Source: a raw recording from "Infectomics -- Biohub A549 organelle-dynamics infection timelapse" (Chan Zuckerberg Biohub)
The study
Live human A549 lung adenocarcinoma cells carrying a fluorescent organelle reporter were filmed on Mantis, a label-free and light-sheet fluorescence microscope, under three conditions: uninfected, Zika virus (MOI 5) or Dengue virus (MOI 5). The collection was made to follow organelles over time with and without infection.

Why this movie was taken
It is one of 12 uninfected control fields (wells B1 and B4); this one is from well B1, with no virus or vehicle added. Top panel: fluorescence, green = SEC61B (endoplasmic reticulum). A viral sensor (magenta) is listed, but this well shows only background there, so its cells appear to lack it. Bottom panel: label-free phase of the same field, one plane. 0.170 µm per pixel; 50 frames, 30 min apart, from 4 h to 28.5 h after the plate's other wells were infected (archive timing, taken as the first frame). Fluorescence is a projection that may miss part of the cells' depth, shown at gamma 0.7 with fixed contrast; the brightest parts can saturate. Bleaching, drift and focus are uncorrected. Fields of one well may overlap. Nobody chose this recording for what it shows; it may be uneventful.

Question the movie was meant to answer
What do the endoplasmic reticulum and the cells' shape, position and number do over about a day without virus?

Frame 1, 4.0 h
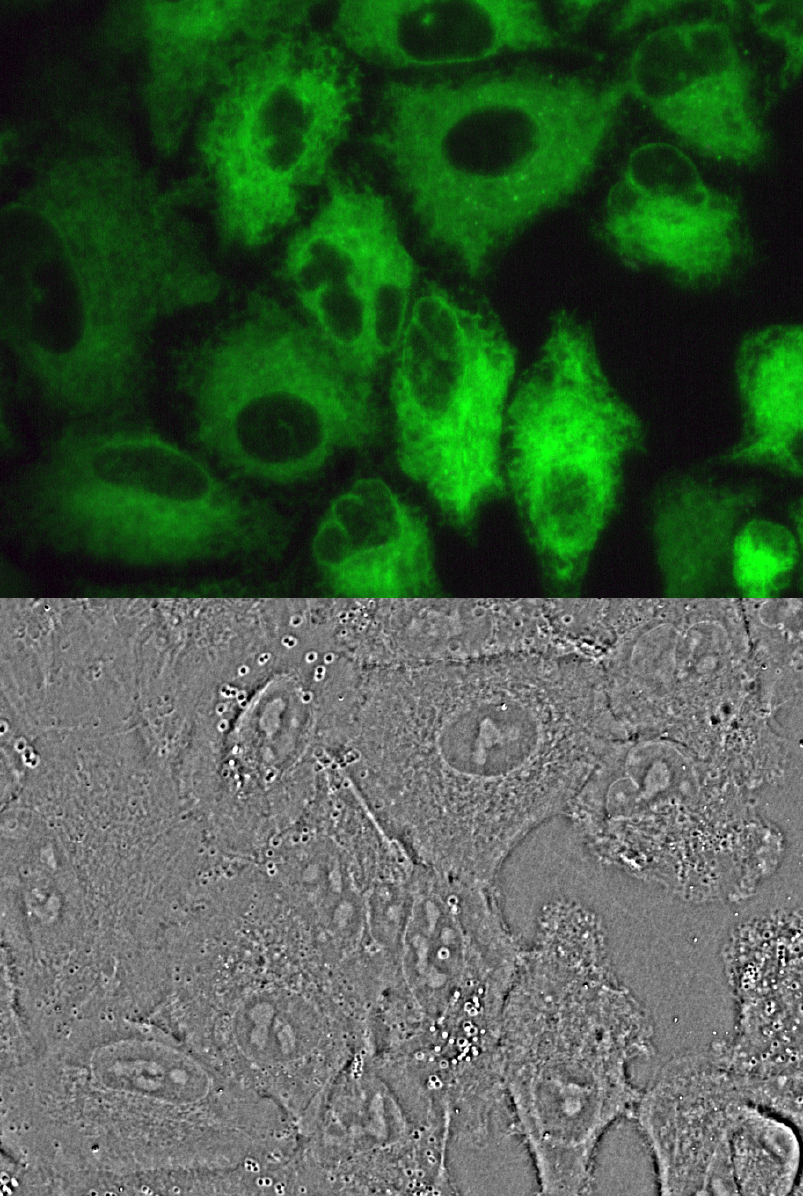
These A549 cells, a lung adenocarcinoma line with an alveolar epithelial character, are in interphase and mostly well spread, in a nearly confluent sheet that still leaves open substrate into which cells could migrate or divide. SEC61B is a subunit of the translocon, the channel that passes new secretory and membrane proteins into the ER, so the reporter outlines that organelle. The ER is continuous with the outer nuclear membrane, which explains the labelled rims around the dark nuclei. It is dense beside the nucleus, where sheets and packed tubules probably overlap in thicker cytoplasm, and frays into a fine network toward the thin cell margins.

Reporter level differs greatly between neighbours, probably from unequal expression as well as cell thickness. Several nuclei are lobed, creased or multiple: one central cell shows several nuclear profiles, and labelled lines crossing other nuclei are probably envelope folds, common in aneuploid cancer cells. Phase shows prominent nucleoli, consistent with active ribosome production, and clusters of refractile granules that may be lipid droplets or vesicles. One small, compact cell at the lower right margin has condensed ER; whether it is poorly spread, dividing or dying is unclear.

Flaviviruses remodel ER into replication sites, so this uninfected well tests how much ER and cell shape change without them.

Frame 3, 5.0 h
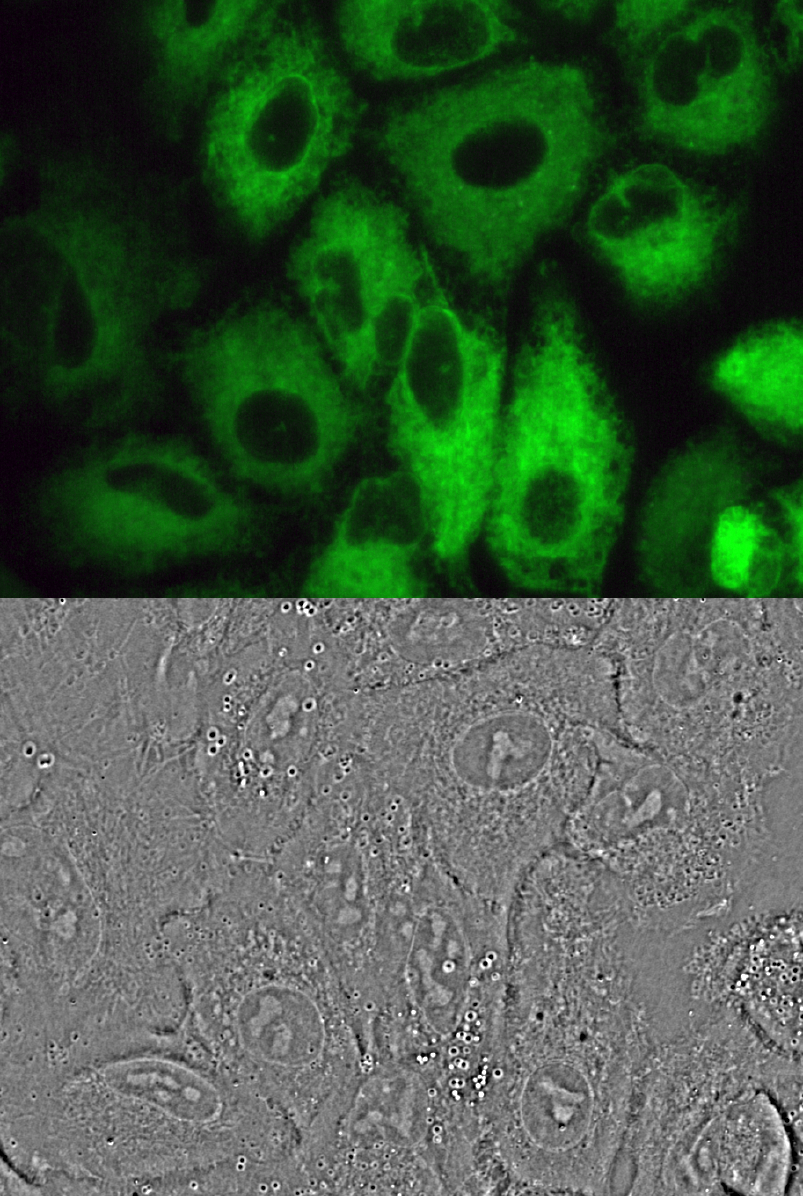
The cells are closing much of the central gap by spreading and migrating, with no division or death visible. The strongly labelled cell beside the gap first broadened around its nucleus while its ER tip drew back slightly, then extended toward the large triangular cell; phase shows cytoplasm across former bare substrate by 5.0 h. Its ER followed but thins at the advancing end, as expected if Rac- and Arp2/3-driven actin leads and microtubules and their motors then pull ER tubules outward.

The neighbour with the folded nucleus raised transient ruffles at its free edge at 4.5 h, probably protrusions that failed to adhere. The cell at the right margin lost its tail and became compact, with concentrated ER; retraction during migration fits, though early rounding is possible.

The small compact cell still has a rimmed nucleus beside its condensed ER, which argues against mitosis. Several fold lines within nuclei vanished, possibly because nuclei turned or the focal plane shifted.

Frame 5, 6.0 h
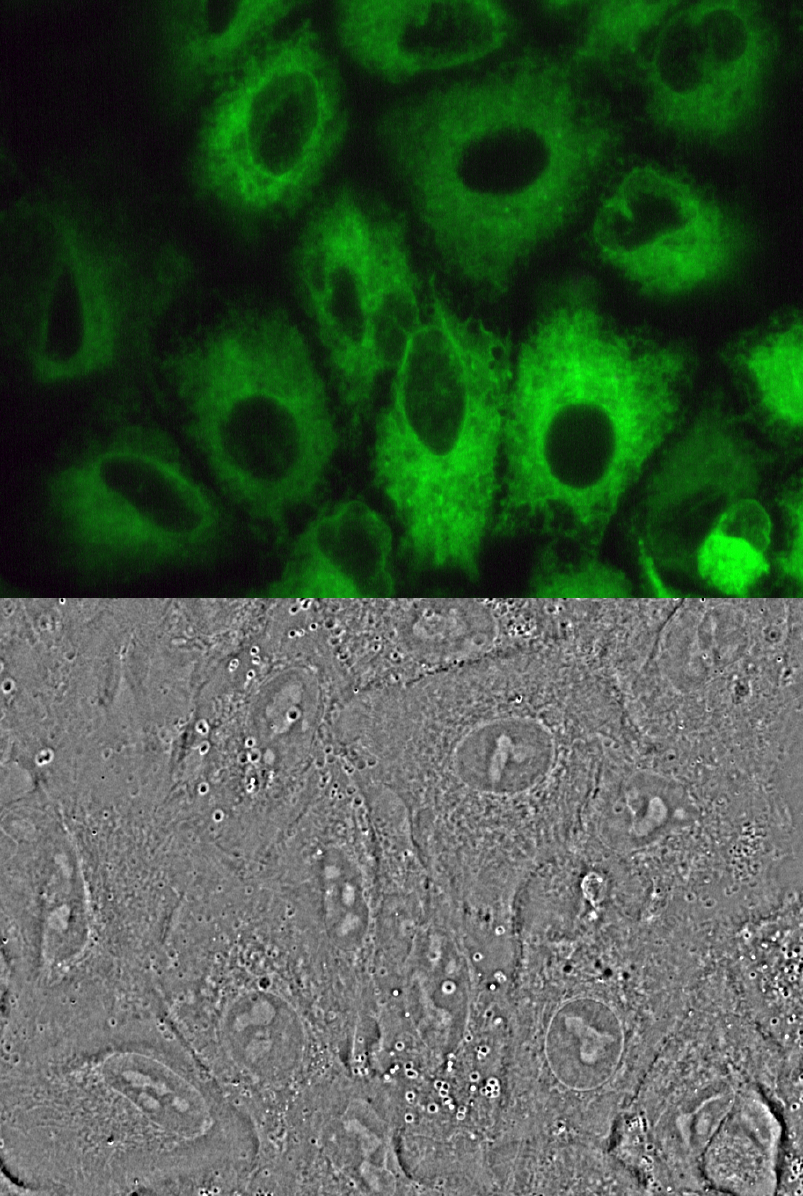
The strongly labelled cell beside the gap is migrating and has changed direction. By 5.5 h it had drawn in the ER tip pointing at the triangular cell and sent ER sideways into the remaining space, while phase showed ruffles between it and the cell with the folded nucleus. Its nucleus moved forward and its rear ER withdrew, as expected when actomyosin and nucleus-cytoskeleton links pull the cell body after a new front. By 6.0 h the ruffles had collapsed to a small ring, perhaps a macropinosome, and phase shows cytoplasm over nearly all of the former gap, so spreading and migration have closed it in about two hours, thin lamellae going ahead of the ER. ER from another cell now enters the vacated space behind it, so neighbours may be sharing out the substrate.

The cell at the right margin ruffled at 5.5 h and now has a fringe of ER tubules, so it is re-spreading; this makes the early rounding I considered unlikely. The small compact cell's nucleus swung round its ER mass but kept its rim, so it is still not in mitosis. No cell divided or visibly died.

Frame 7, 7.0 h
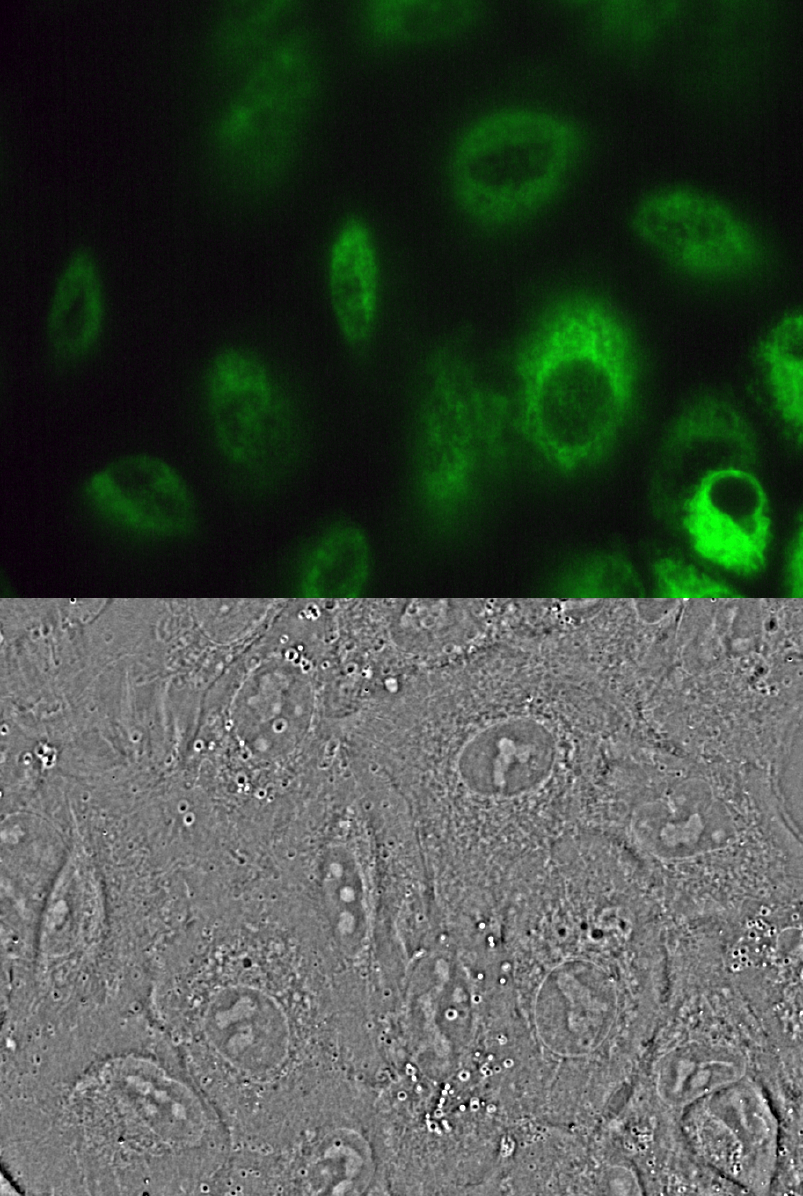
The ER has not collapsed: phase shows the cells still spread, with intact nuclei and nucleoli. The fluorescence focal plane shifted at 7.0 h, probably upward, so thin peripheral ER drops out and the dim signal says nothing about SEC61B level.

Instead, the reporter now probably outlines the cells' domed tops, with grainy label across several nuclei, including that of the cell with the folded nucleus, as expected where ER and upper nuclear envelope cover them. The strongly labelled cell and the small compact cell keep crisp perinuclear ER and dark nuclei, so they are probably taller, while the granule-rich cell on the strongly labelled cell's other flank is only a blur, suggesting a flatter body.

Before the shift, the strongly labelled cell spread its ER forward as a broad front by 6.5 h, and phase shows its nucleus following through 7.0 h, so its migration continues. The ring I called a possible macropinosome was gone by 6.5 h. The compact cell keeps a smooth nuclear rim, again against mitosis. No division or death is visible.

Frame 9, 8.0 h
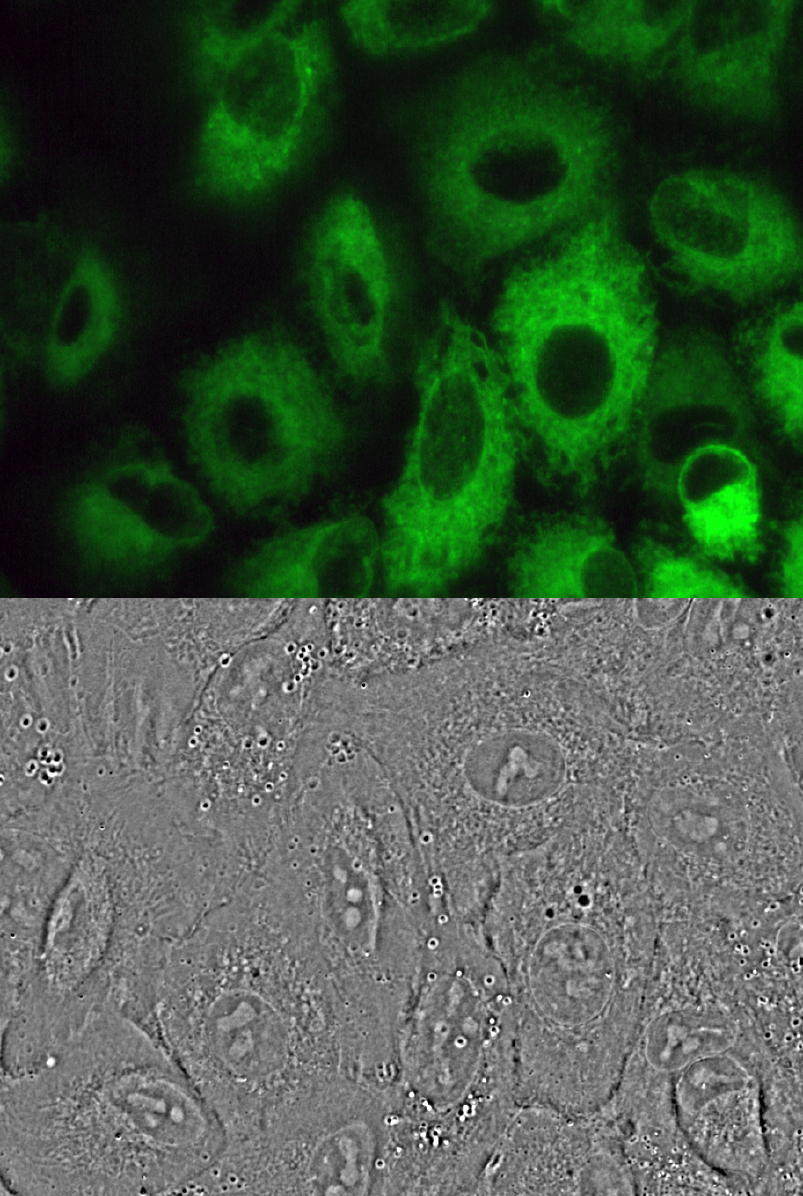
The ER stayed an intact network throughout. Reticular ER and tubules reappear gradually in nearly every cell between 7.0 and 8.0 h as the focal plane returns, so I read the added signal as recovered focus, not new ER or SEC61B. The granule-rich cell still carries grainy label across its nucleus while the strongly labelled cell's is dark, supporting a flatter body whose upper envelope lies near the focal plane.

The strongly labelled cell's nucleus moved about 6 µm toward the large triangular neighbour while that neighbour's nucleus stayed within about 1 µm, so this is real movement, slow and probably driven by actomyosin. Beside it, the granule-rich cell holds ER strands in a narrowing tip, and its refractile granules, mostly at the opposite end at 7.0 h, now also line that tip, perhaps carried by microtubule motors.

The compact cell keeps a bright nuclear rim with ER packed at one pole, and phase shows an intact nucleus, so it remains in interphase. No cell divided or visibly died.

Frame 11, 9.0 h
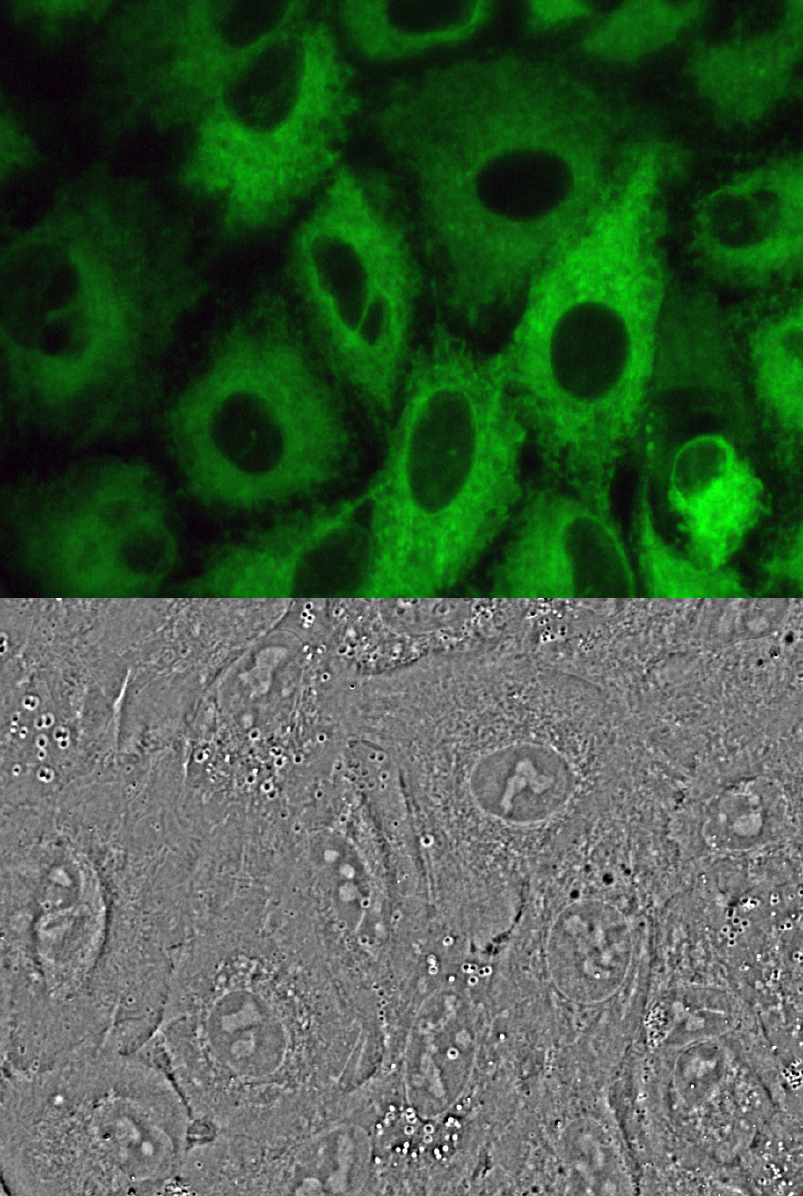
The strongly labelled cell is polarising, turning from a broad shape into a spindle. By 8.5 h it pushed an ER-filled process between the large neighbour and the cell to its right, and this lengthened by 9.0 h. Its nucleus followed by about 4 µm and phase no longer shows its broad trailing border, consistent with front protrusion coupled to rear contraction. The nucleus of the right-hand neighbour, the folded-nucleus cell of the first hours, moved about 7 µm away over the same hour; whether that cell was displaced or left on its own is unclear.

The compact cell is now spreading: its smooth ER mass grew a ragged fringe of tubules from 8.5 h, and its sharp phase border faded. The early ambiguity thus resolves toward a poorly spread interphase cell, neither dividing nor dying.

The granule-rich cell drew in its ER tip and broadened there. Crisper nuclear rims elsewhere probably reflect a deeper focal plane, which also separates the central cell's nucleus into a large and a small profile. No cell divided or visibly died.

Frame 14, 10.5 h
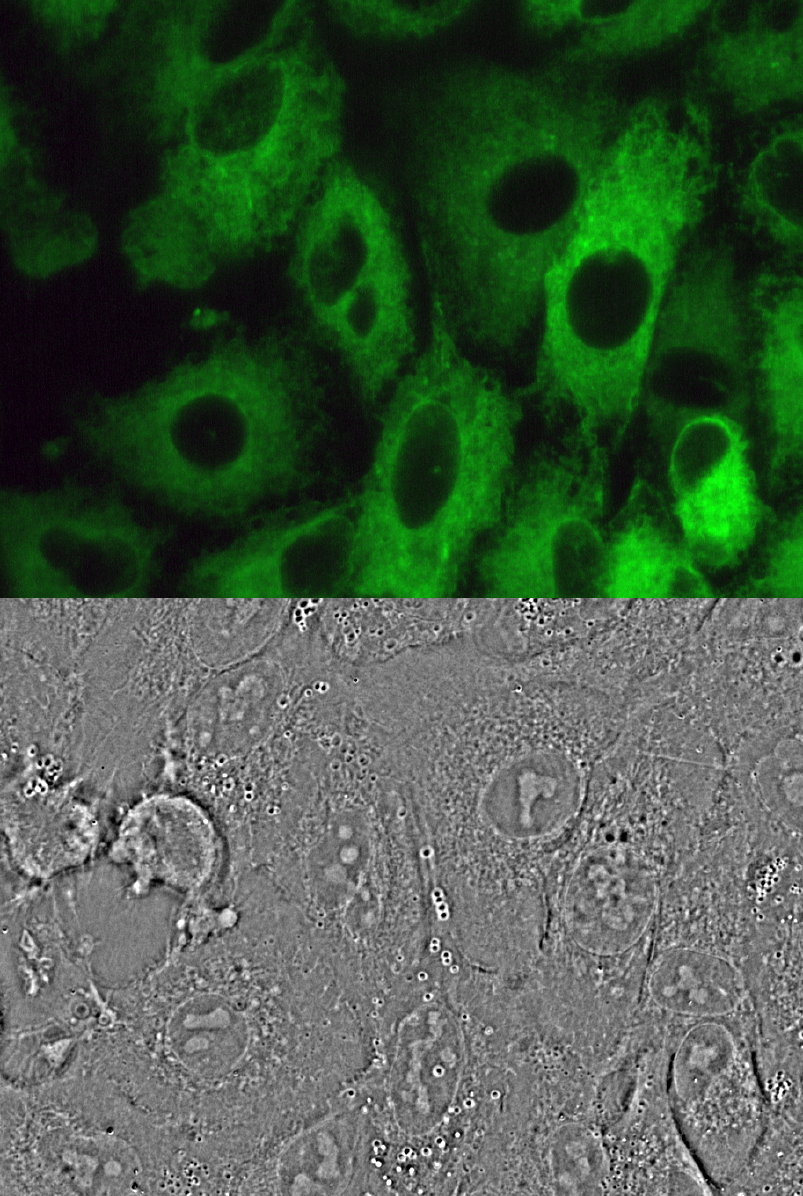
The large cell at the left margin has entered mitosis, the first in this field. Its creased nucleus turned grainy in phase by 9.5 h. By 10.0 h the nuclear outline was gone and condensed chromosomes formed a rosette of rod-like arms, with SEC61B excluded from them but reaching between them. That is prometaphase: CDK1 activity has probably dismantled lamina and envelope, letting ER membranes into the nuclear area. By 10.5 h its spread body had given way to two rounded, ER-containing lobes with strong phase halos, separated by a gap, on cleared ground crossed by strands and irregular clumps. Some of these carry SEC61B, so they are probably membrane left behind by retraction. Late cytokinesis fits best; violent mitotic blebbing or death in mitosis cannot be ruled out, since part of the cell lies beyond the frame.

The strongly labelled cell's nucleus advanced about 9 µm while its rear withdrew, but its front broadened, so the spindle form was transient. A dent in the nucleus's leading side faces dark granules.

The compact cell's spreading, which I reported at 9.0 h, stalled: its border sharpened and its ER fringe shortened.

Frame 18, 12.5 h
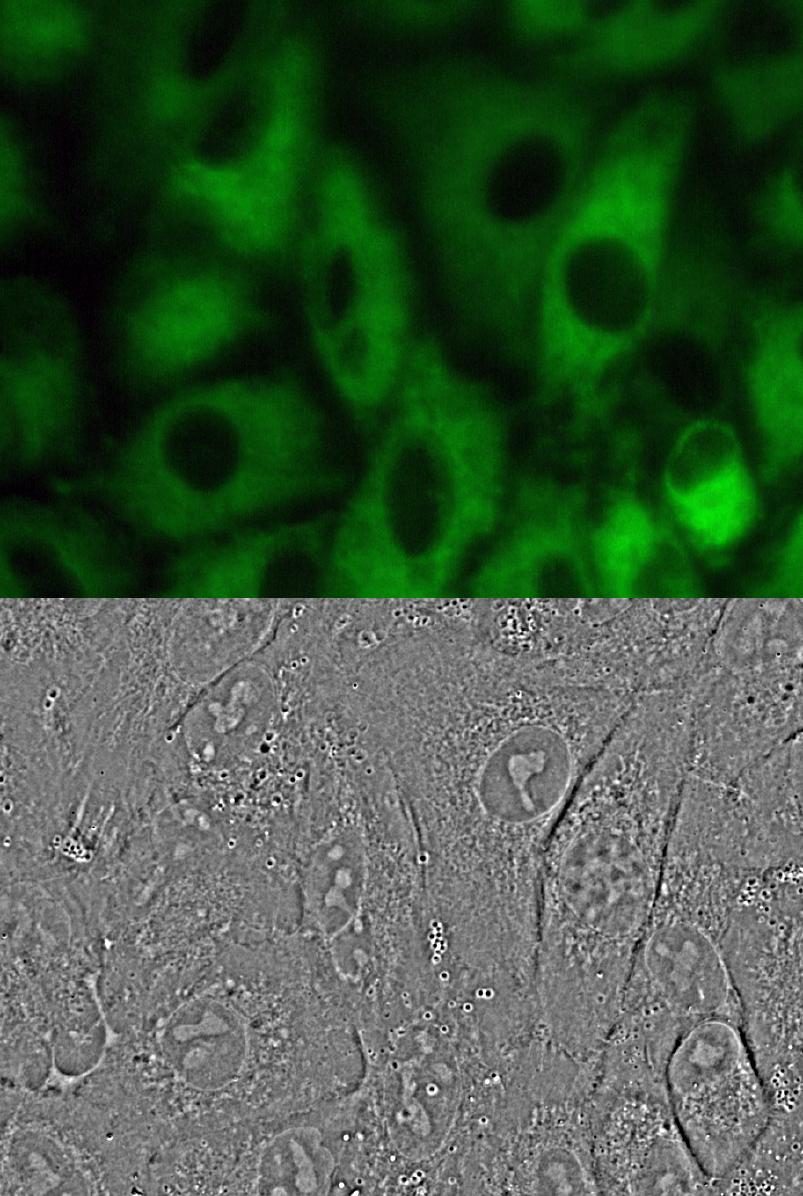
The large left-margin cell completed division: the two rounded lobes have become daughters. By 11.0 h they had flattened side by side, with a cleft between them and SEC61B around dark nuclear areas, implying ER had re-enclosed the chromatin. By 12.5 h phase shows nucleoli in the inner daughter, and both have respread over most of the cleared ground, where some retraction strands persist, consistent with falling CDK1 activity and renewed adhesion.

The strongly labelled cell almost stopped advancing: its nucleus moved only about 2 µm in two hours, lost its dent by 11.0 h and rounded, while its front narrowed into a spindle with sharp flanks in phase. Its nucleus has looked mottled in phase since about 11.0 h, yet keeps a sharp SEC61B-free outline; late interphase or early prophase is possible, but granules overlying it could look the same.

The compact cell stays compact, with polar ER. The ER blur at 12.5 h is lost focus, since phase shows intact cells.

